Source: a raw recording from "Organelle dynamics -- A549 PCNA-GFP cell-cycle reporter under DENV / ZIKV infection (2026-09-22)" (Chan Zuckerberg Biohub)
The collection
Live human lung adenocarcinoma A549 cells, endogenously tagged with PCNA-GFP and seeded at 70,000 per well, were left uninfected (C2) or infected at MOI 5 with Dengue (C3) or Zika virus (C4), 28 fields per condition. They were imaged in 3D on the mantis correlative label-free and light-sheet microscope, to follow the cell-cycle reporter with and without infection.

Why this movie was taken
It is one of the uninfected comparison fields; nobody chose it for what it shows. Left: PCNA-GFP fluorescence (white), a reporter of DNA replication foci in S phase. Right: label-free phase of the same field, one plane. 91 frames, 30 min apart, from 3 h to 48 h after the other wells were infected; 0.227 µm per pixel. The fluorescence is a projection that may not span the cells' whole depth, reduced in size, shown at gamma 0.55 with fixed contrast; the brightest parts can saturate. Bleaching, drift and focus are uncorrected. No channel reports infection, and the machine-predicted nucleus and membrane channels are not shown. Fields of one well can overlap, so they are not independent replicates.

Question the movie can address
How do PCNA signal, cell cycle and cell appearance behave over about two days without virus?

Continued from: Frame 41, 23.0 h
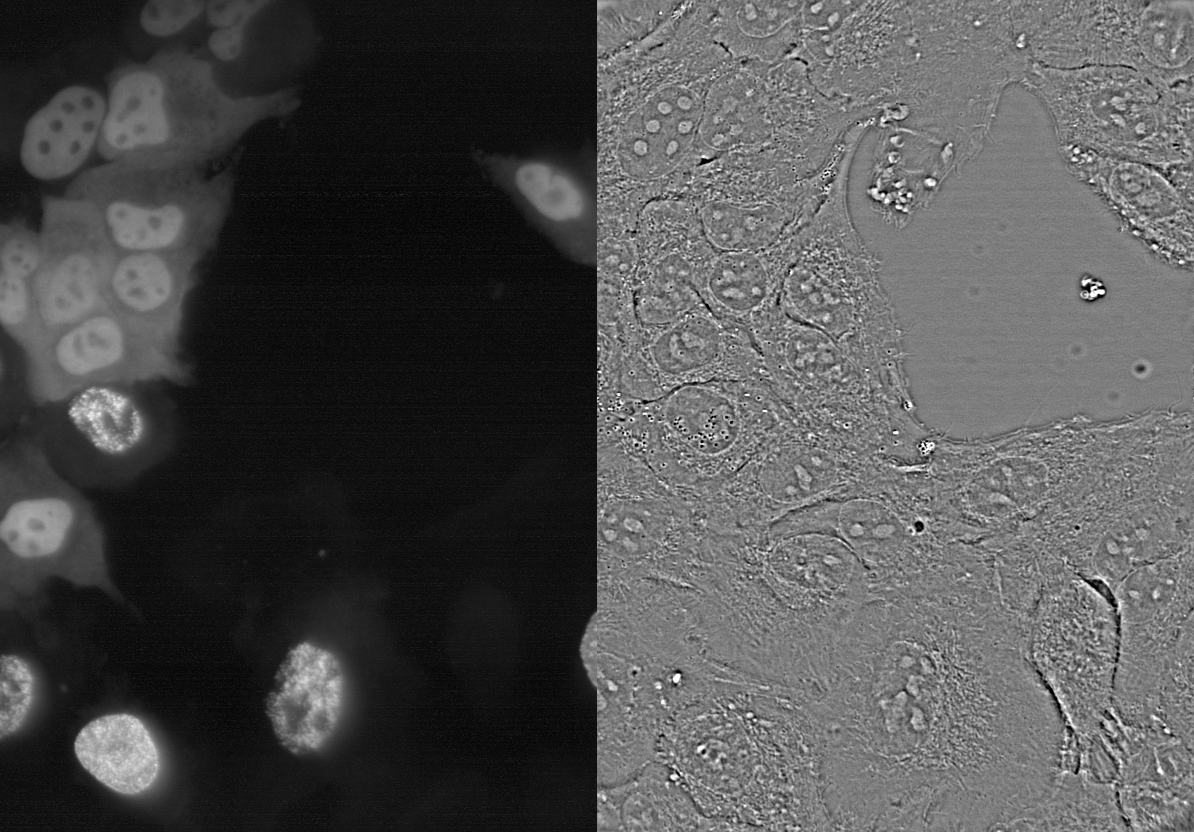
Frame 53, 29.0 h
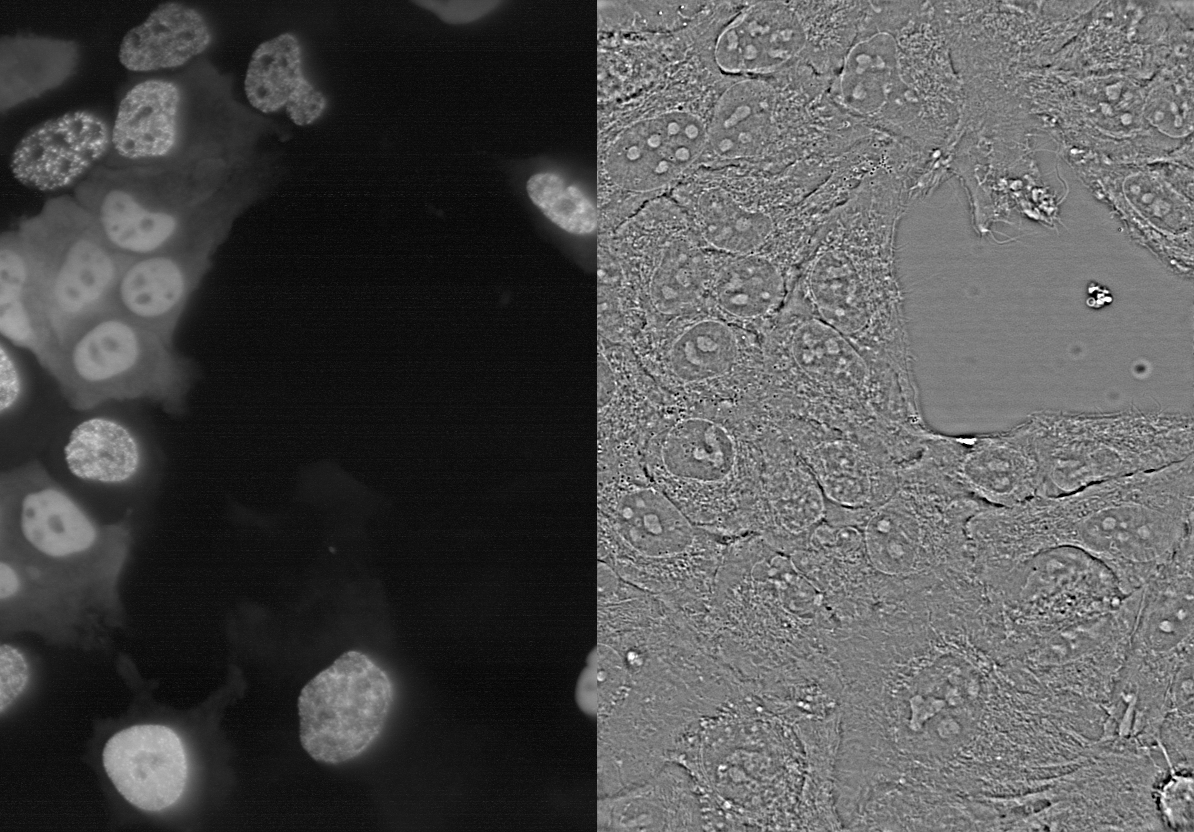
The second wave into S phase spreads, with five more nuclei starting to load PCNA at replication sites. The nucleus at the top of the bright cluster goes from smooth at 23.5 h to patchy at 24.0 h, about 14.5 h after its birth at 9.5 h. Its sister, the uppermost of the four smooth nuclei below it, shows no foci, so sisters can leave G1 at very different times. The right-edge nucleus follows by 24.0 h. The topmost cell's two daughters, including the irregular one, are speckled by 24.5 h, after only about 6 h in G1. The neighbour with round nucleoli stays nearly smooth until about 28.0 h and is covered in discrete foci at 29.0 h; having carried none since 3.0 h, it spent at least 25 h in G1.

The broad, flat cell's coarse patches give way to finer, more even speckle as its nucleus enlarges, and the nucleus below the cluster also still replicates, so coarse texture alone does not mark late S. The lowest nucleus has enlarged while its foci fade steadily, without gathering into late-S clusters. Faint, fine foci remain at 29.0 h, so replication is probably dwindling or stalling rather than finished.

Two weakly tagged cells divide: the one at lower right is a blebbing pair at 23.5 h, and one bordering the open substrate is two round bodies at 26.0 h that flatten by 27.0 h.

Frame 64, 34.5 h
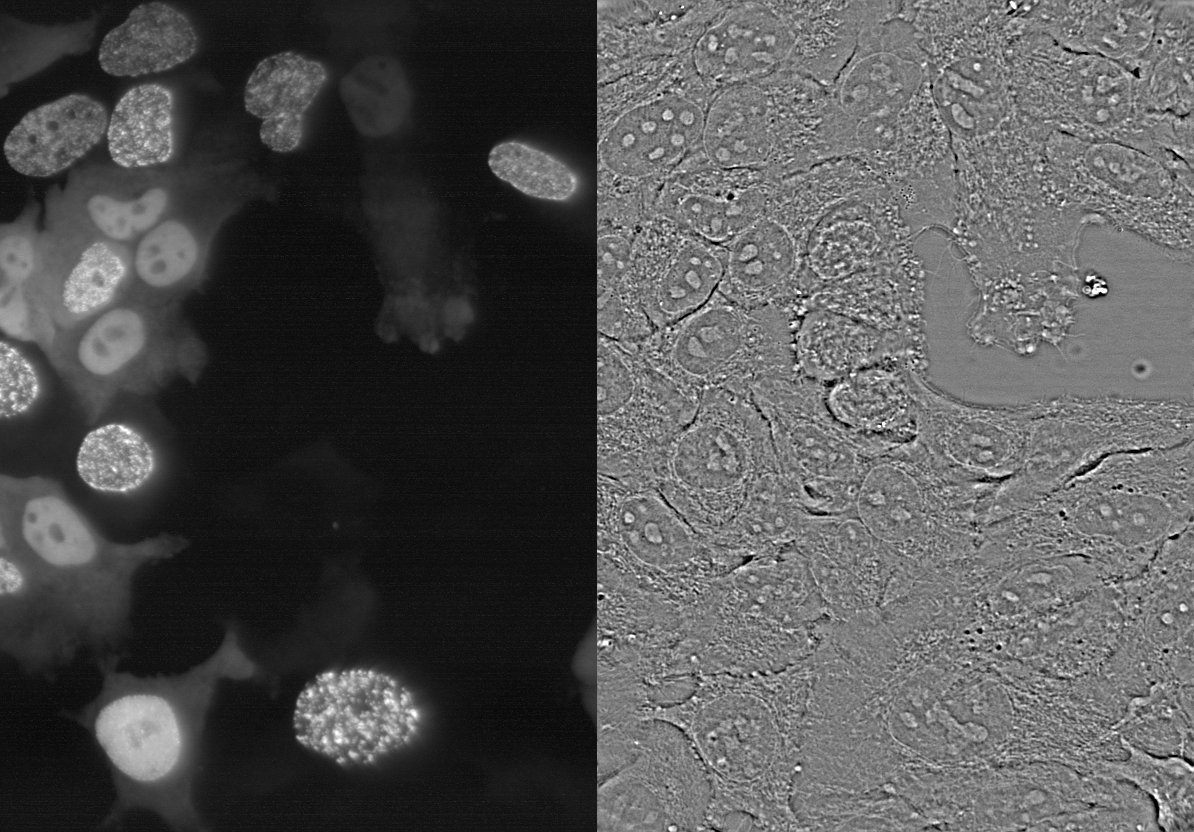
The broad, flat cell near the bottom is moving into a later stage of S. Its nucleus was finely speckled until about 31 h, became patchy by 32.5 h, and at 34.5 h is packed with bright, coarse foci over a darker background. More of its PCNA is probably loaded onto clustered heterochromatin forks, at least 12.5 h after its foci appeared. The nucleus below the cluster sharpens more modestly.

Two smooth nuclei begin replicating, ending G1: one of the four in the cluster shows foci at 31.0 h, and a small one at the left edge by 32.0 h. The other three in the cluster remain smooth. The nucleus with round nucleoli shifts from discrete foci to finer, dimmer speckle. The lowest nucleus stays large and intact and still carries faint, fine foci, many at the rim. Its S phase has therefore probably not ended, and slow or stalled replication fits better than G2.

A weakly tagged cell beside the gap is round at 33.5 h and two bodies at 34.0 h, when the cell next to it is also round, with a metaphase plate; that second cell is dividing at 34.5 h. A dim, tagged cell migrates in from the top, its ruffled front advancing onto the open substrate.

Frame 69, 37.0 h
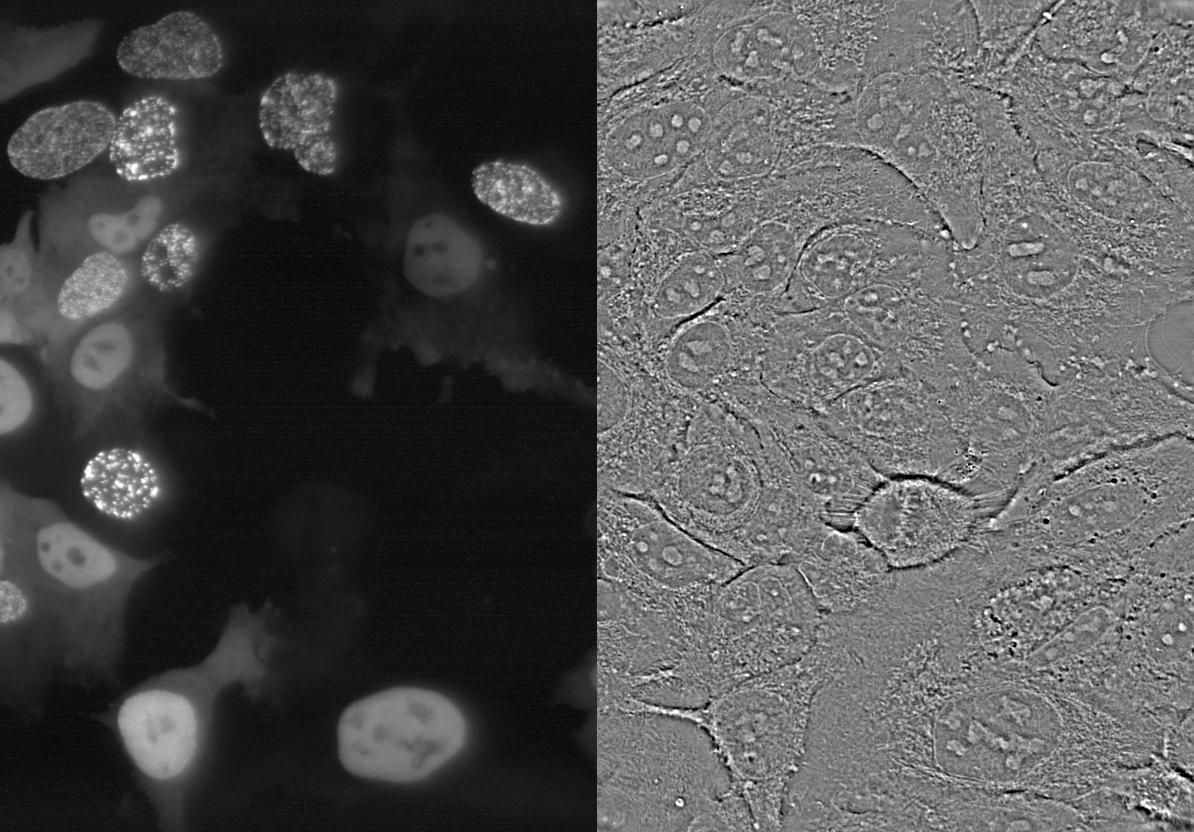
The broad, flat cell has finished replicating its DNA. Its crowded foci thin to separate spots over released, diffuse PCNA at 35.0 h and are gone by 35.5 h, ending an S phase of about 13 to 14 h and confirming the late-S reading. A left-edge nucleus repeats this collapse between 35.5 and 36.5 h. The nucleus below the cluster gathers its clamps into bright, separate clusters, probably approaching the same exit some 16 h after starting.

A second of the cluster's four smooth nuclei enters S abruptly: PCNA is still diffuse at 36.5 h but concentrated in patchy foci at 37.0 h, ending a G1 of about 21 h. Its sister, born in the same 16.0 h division and lowest in the cluster, stays smooth. The lowest nucleus of the field loses its last faint foci at about 37 h. They faded over many hours instead of collapsing from coarse clusters, so it may not have completed S in the usual way.

The weakly tagged rounded cells beside the gap flatten and show nucleoli again, as expected after division, while another rounds into probable mitosis at 37.0 h, tethered by retraction fibres. The migrating dim cell, with a small PCNA-filled body beside its nucleus that is probably a micronucleus, and its neighbours have nearly closed the open substrate.

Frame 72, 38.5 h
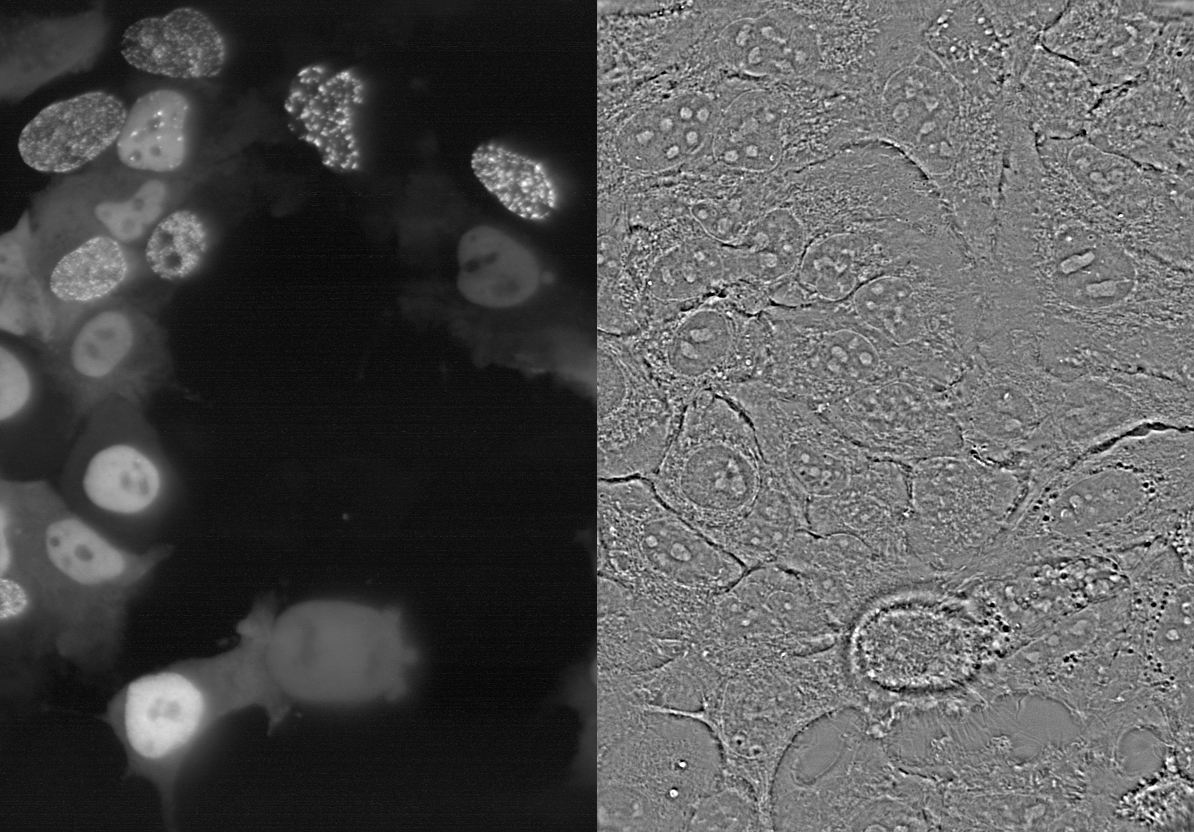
The broad, flat cell near the bottom has carried its replicated genome from G2 into mitosis. Its PCNA is still confined to a smooth nucleus at 37.5 h but fills the whole cell at 38.0 h, while the cell is still angular, so envelope breakdown preceded full rounding. By 38.5 h it is compact, having left retraction fibres and open substrate behind, and two faint dark bands may be separating chromosomes. Its G2 lasted about 2 to 3 h. As a daughter of the giant cell, which reached this stage at 14.5 h, it has completed a cycle in about 24 h: roughly 7 h of G1, 13 to 14 h of S, then G2 and mitosis.

The nucleus below the cluster leaves S as predicted: bright clusters at 37.0 h collapse to a few small, mostly peripheral spots over released PCNA at 37.5 h and are almost gone by 38.5 h, after about 17 h of replication. A nucleus at the top of the cluster makes the same switch between 38.0 and 38.5 h, while the irregular nucleus at the top gathers coarser foci, probably approaching late S.

The lowest nucleus remains smooth. The weakly tagged rounded cell respreads, probably after dividing.

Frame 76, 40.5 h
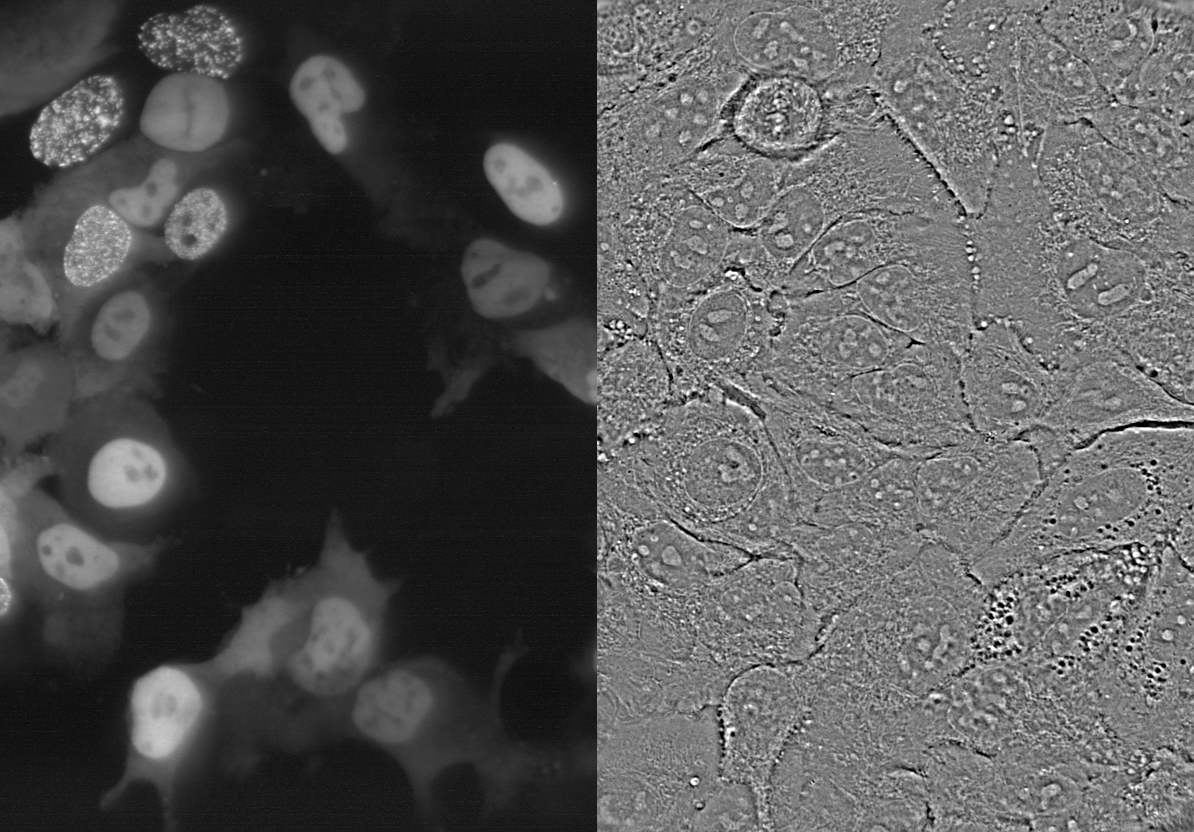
The daughters of the broad, flat cell rebuild their nuclei and spread back over the substrate it had vacated. At 39.0 h two blebbing bodies already show faint nuclear outlines. The larger daughter's nucleus is curved and lobed through 40.0 h, then a broader, indented body at 40.5 h, probably as decondensing chromatin expands and PCNA import continues. Much PCNA remains cytoplasmic.

The irregular nucleus at the top leaves S as predicted, and strikingly fast: crowded coarse foci at 38.5 h, smooth PCNA at 39.0 h. The right-edge nucleus takes longer, with bright clusters at 39.0 h, a few spots at 39.5 h and smooth PCNA at 40.0 h.

The nucleus at the top of the cluster loses its last spots by 39.0 h, and at 40.5 h its cell is round, with a dark metaphase plate, after a G2 of about 1 to 2 h. A left-edge cell rounds with diffuse PCNA at 40.0 h and is re-forming a nucleus by 40.5 h. The lowest nucleus still has not moved on.

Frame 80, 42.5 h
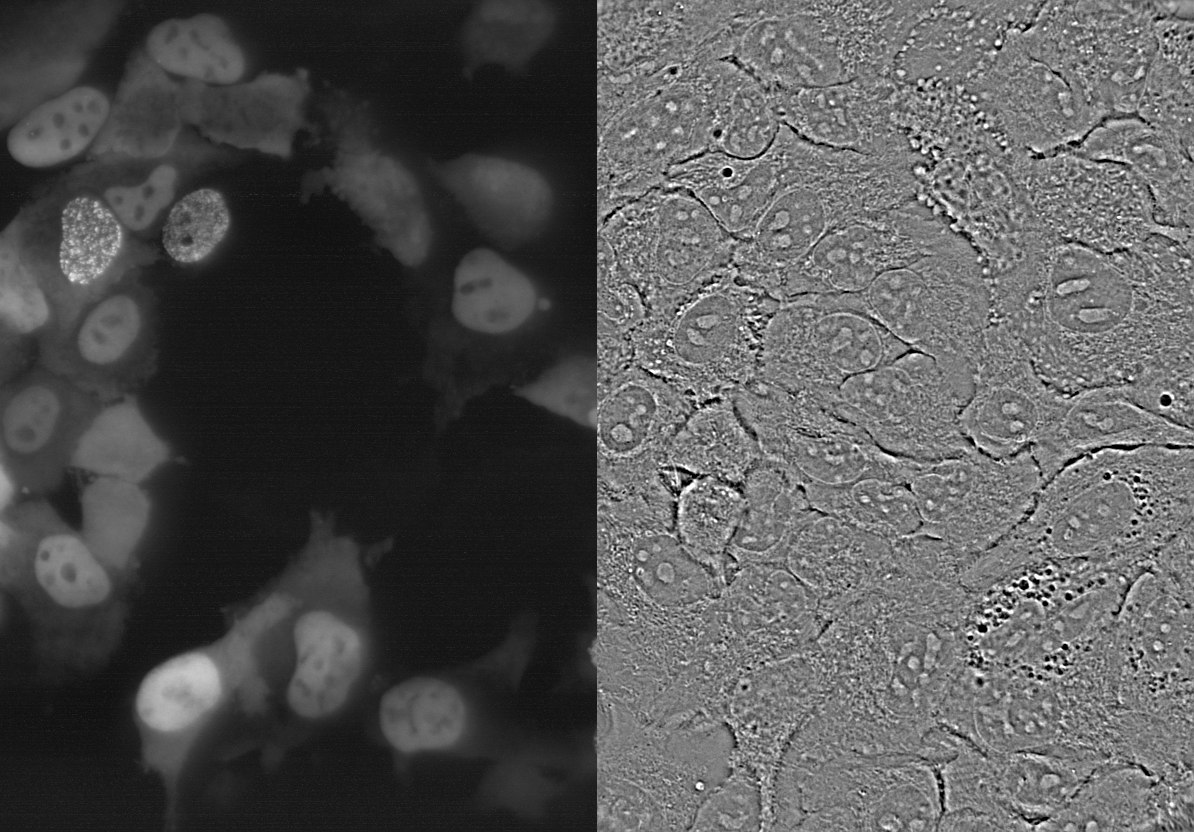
Four cells that recently finished S phase now complete or enter mitosis. The metaphase cell at the top of the cluster has separated into two daughters by 41.0 h, about 31.5 h after its own birth, and they flatten with PCNA still cytoplasmic. In the irregular-nucleus cell, PCNA escapes the nucleus by 41.0 h, after a G2 of about 1.5 to 2.5 h. By 41.5 h it is two blebbing bodies. They respread by 42.5 h, which fits division better than death, but one is now granular and holds little PCNA while the other is elongated and bright, so the division looks unequal. The nucleus below the cluster holds its PCNA until 41.5 h, shows a rounded cell at 42.0 h and is two daughters at 42.5 h. Its long S was followed by a longer G2, about 3 to 4 h, and its whole cycle took about 35 h. The right-edge cell loses nuclear confinement only at 42.5 h.

Two upper nuclei finish replicating. One drops from crowded foci to smooth PCNA within 30 min; the other, the round-nucleolus cell, passes through sparse large foci at 41.5 h and a few rim spots at 42.0 h. Two cluster nuclei still replicate, one with coarsening foci, while the lowest nucleus remains smooth and intact.

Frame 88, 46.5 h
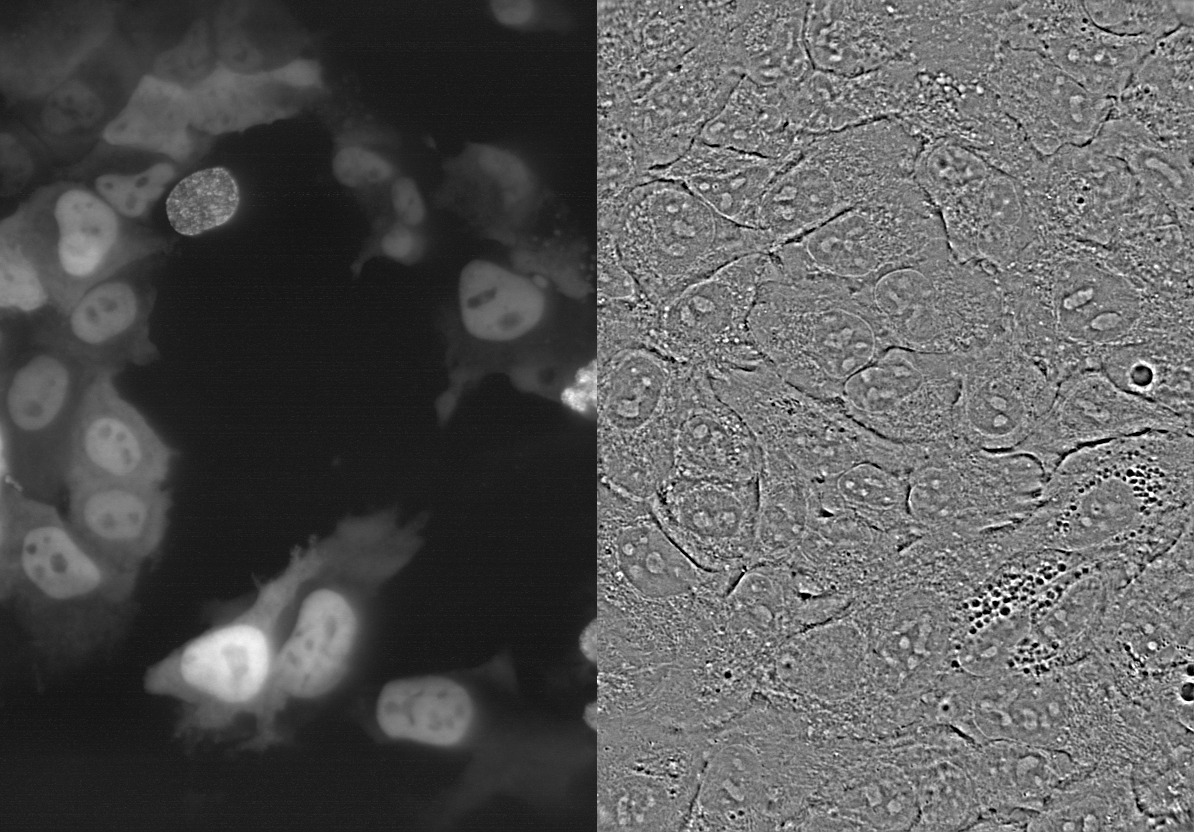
Two upper cells that had just finished S phase now enter mitosis. The nucleus with round nucleoli still holds its PCNA at 43.0 h, but its cell is rounded with diffuse PCNA by 44.0 h, after a G2 of about 1 to 2 h; its neighbour rounds by 44.5 h. Dim nuclear profiles there at 46.5 h are probably their daughters. The right-hand cell is round with a metaphase plate at 43.0 h, is two bodies at 43.5 h and respreads from 44.0 h.

The lower new daughters show faint nuclear outlines at 43.0 h and clear nuclei by 44.0 h, which keep gaining contrast as import continues. The daughters at the cluster's top still lack clear nuclear PCNA. The irregular-nucleus cell's brighter, elongated progeny re-forms about three small, uneven nuclear profiles, while the granular body beside it shows no clear nucleus, possibly from faulty chromosome segregation.

One cluster nucleus finishes S: its foci merge into fewer, larger spots by 45.0 h and are gone by 45.5 h. Its neighbour still replicates. The lowest nucleus, without visible foci since about 37 h, neither divides nor regains them as its cell heaps up and blurs. An arrest after slow or incomplete replication would fit, though a G2 hold cannot be excluded.

